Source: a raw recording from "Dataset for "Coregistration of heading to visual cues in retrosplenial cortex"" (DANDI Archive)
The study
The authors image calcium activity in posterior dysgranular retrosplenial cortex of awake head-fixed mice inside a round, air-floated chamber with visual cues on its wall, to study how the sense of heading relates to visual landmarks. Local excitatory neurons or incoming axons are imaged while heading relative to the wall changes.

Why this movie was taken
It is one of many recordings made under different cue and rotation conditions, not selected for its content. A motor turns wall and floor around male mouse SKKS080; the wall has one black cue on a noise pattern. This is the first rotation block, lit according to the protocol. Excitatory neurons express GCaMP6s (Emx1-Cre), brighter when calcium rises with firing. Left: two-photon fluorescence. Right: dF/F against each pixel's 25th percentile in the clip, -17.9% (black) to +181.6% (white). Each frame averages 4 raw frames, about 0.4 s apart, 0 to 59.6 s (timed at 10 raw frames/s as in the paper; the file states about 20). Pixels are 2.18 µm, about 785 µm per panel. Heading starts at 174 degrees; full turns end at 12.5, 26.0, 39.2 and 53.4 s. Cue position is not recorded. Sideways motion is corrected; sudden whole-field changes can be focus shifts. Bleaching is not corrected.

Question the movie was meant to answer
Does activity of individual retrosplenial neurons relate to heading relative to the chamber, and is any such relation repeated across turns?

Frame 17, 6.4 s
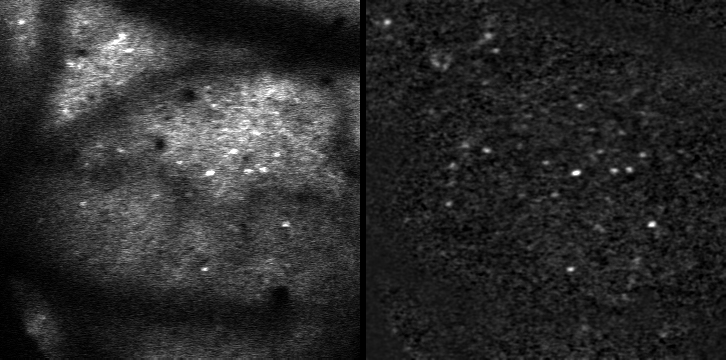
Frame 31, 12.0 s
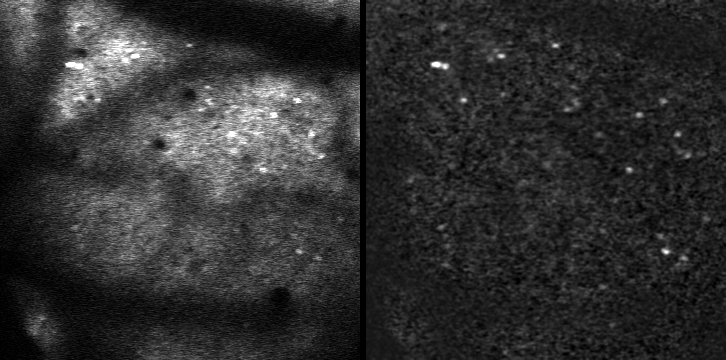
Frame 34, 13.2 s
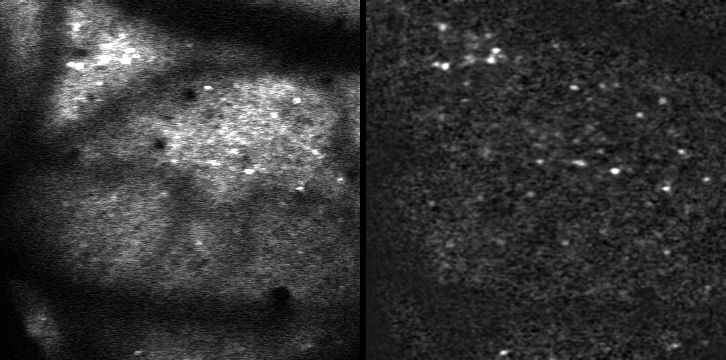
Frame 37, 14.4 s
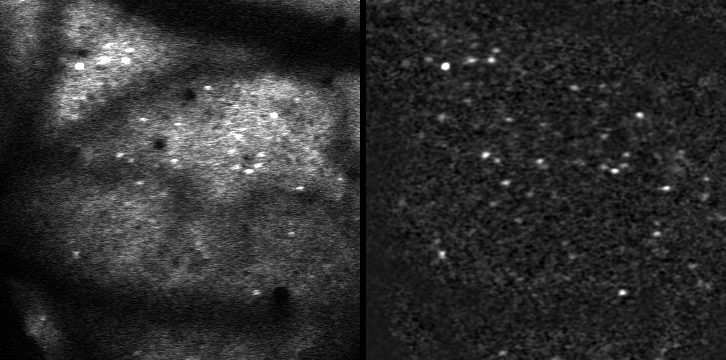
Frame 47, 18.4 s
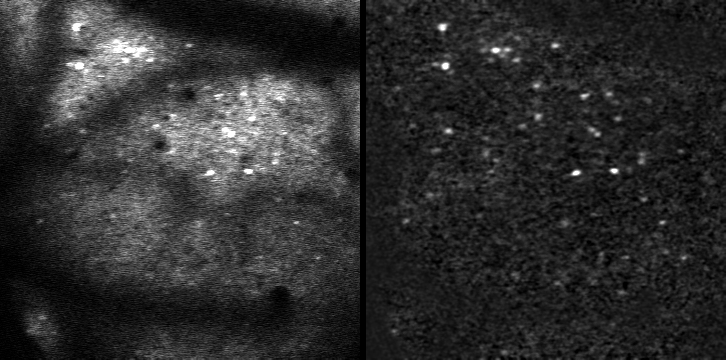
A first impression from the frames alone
Two touching neurons trade activity over nearly complementary headings, then both go silent for a whole turn. Seen: one partner is on alone or dominant at 10.0-12.0 s (about 100-165 degrees), 47.6-48.0 s (about 18-25) and 50.8 s (about 97). The other dominates at 13.2-15.2 and 18.4 s (about 180-340), 43.2-44.0 s (about 280-302) and 54.4-56.0 s (about 200-245). They overlap at 4.8, 12.0 and 45.6 s, near 165-180 and 325-345 degrees. Together they would cover much of the circle as opposed halves. Exceptions: the second partner is dark at 1.6-3.2 s, the first is missing late in turn two, and neither stands out in the displayed frames of turn three. Inference: neighbours with opposed broad fields, perhaps through shared inhibition or inputs of opposite sign. The notes describe single handovers but not this repeated split.

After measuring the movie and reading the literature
Neighbouring neurons do not reliably trade activity
Two touching brain cells seemed to take turns as the mouse's surroundings rotated, but full traces show them on together at least as often as chance predicts in both recordings of the pair, leaving only a weak, non-significant hint of opposite heading preferences.

What could not be run comes first: no z-stack, no unclipped data, no further rotation blocks of this pair. One test also leans against my reading: the cells' heading-averaged curves are mildly opposed in both recordings (r=-0.40 each; combined p=0.07).

As the chamber turns around a head-fixed mouse, some retrosplenial neurons fire at particular headings. The first reader proposed that two touching cells split the circle. They are two real, separate cells: each can be bright while the other is near baseline, and most listed frames are correct. Neither motion nor image match distinguishes the states.

The trading does not hold in complete traces. The cells are on together in 29 frames against 19.6 expected by chance, and exclusively in 53 of 82; correlation is +0.24. This survives thresholds, neuropil factors, the dF/F panel and less clipped pixels. Stretches such as 54.0-55.6 s, assigned to the right cell, have the left cell on too. The right cell favours headings near 295 degrees; the left cell has no field that repeats across turns (r -0.09).

The joint silence is half right. The right cell is quiet for 22 s, including turn three; the left cell fires at 27.2 s. Skipping a turn is common: 8 of 12 strongly active ROIs do so.

In rec_16005610, the same two cells (field aligned within 0.4 px) have correlation 0.00 and 7 joint frames against 6.4 by chance; neither is significantly tuned. Across both recordings the frame correlation is +0.12 (P as low 0.82). A synthetic opposed partner gives -0.42 and -0.24, so strong reciprocity should have shown, though with turn three silenced it reached only p=0.07. A weak opposed preference remains possible for this pair, which was picked by eye.

Anti-correlated neighbours are not significantly in excess in any of four recordings. An apparent excess at 25-50 µm was made by local surround subtraction.

Could processing create this? Showing selected still frames from 60 s probably did create the impression of alternation. Four-frame averaging and GCaMP6s decay prolong plateaus, favouring overlap by up to seconds, and could hide fast alternation but not opposed half-circle fields lasting several seconds. Clipping flattens peaks. The clip covers 600 of 1950 raw frames.

Seen: two independently timed cells in two recordings of one mouse. Untested: any cause. Nearest known is PMC7438634, neighbours with opposite locomotion modulation in retrosplenial cortex; the source paper already reports preferences tiling the circle. Nothing here is established as new.

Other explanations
1. Weak opposed heading preferences with variable gain: for, -0.40 in 2 of 2 recordings, B peaking near 315 deg in both mean curves; against, combined p=0.07 on a pair picked by eye in one recording, A unreliable in both. About 13%; still ordinary unlike neighbours, not evidence of interaction.
2. Reciprocal suppression by shared inhibition: predicts fewer joint frames than chance; found 29 vs 19.6 and 7 vs 6.4. No inhibitory cell imaged or manipulated. About 2%.
3. Focus or lateral shift swapping cells: no motion or image-match difference between states, long joint epochs; no z-stack. About 2%.
4. Crosstalk or one cell split in two: separate outlines, exclusive states. Below 1%.
5. Fixed-lag sequence: r 0.65 at +8 s in 608, but the 610 peak is at -9.6 s (0.53). About 3%.
Turn-three silence: activity falls modestly (about 0.035 to 0.023), and 8 of 12 strongly active ROIs have a silent turn.

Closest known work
Nearest: PMC7438634 (opened, passages), mouse RSC two-photon: simultaneously recorded neighbouring neurons with opposite locomotion modulation, and retinotopic organisation; differs in variable (running, visual position; not heading). PMC10082791 (opened, parts): same data, heading preferences tile 360 deg; no neighbour-pair test seen. PMC8851479 (opened, passages): HD cells intermingle with other cell types in entorhinal cortex/parasubiculum; other area, freely moving. PMC5557927 (opened, passages): RSC place-like cells by layer. PMC6055052 (not opened, search text): model of bidirectional RSC cells, opposition within one cell. PMC13181125 (opened, no match). Nothing is left as new.

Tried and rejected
Thresholds 40, 60, 80; neuropil factors 0, 0.7, 1; dF/F panel; rim pixels: none made 608 anti-correlated, 610 ranged -0.11 to +0.12. Lag peak not shared. Anti-correlated neighbours vs shuffled positions in 4 recordings: p 0.78, 0.17-0.19, 0.10, 0.49, none significant. Apparent excess of negative pairs at 25-50 µm (18-19%) vanishes without local surround subtraction (about 2%, not above farther pairs), so it is an analysis artefact. Tuned neighbour pairs more than 120 deg apart in 608: 3 of 17 (18%), vs 11-15% at 50 µm and beyond; in 610, 0 of 4. My first draft said the second recording shows no opposition; a check made me narrow that to no frame-level opposition.

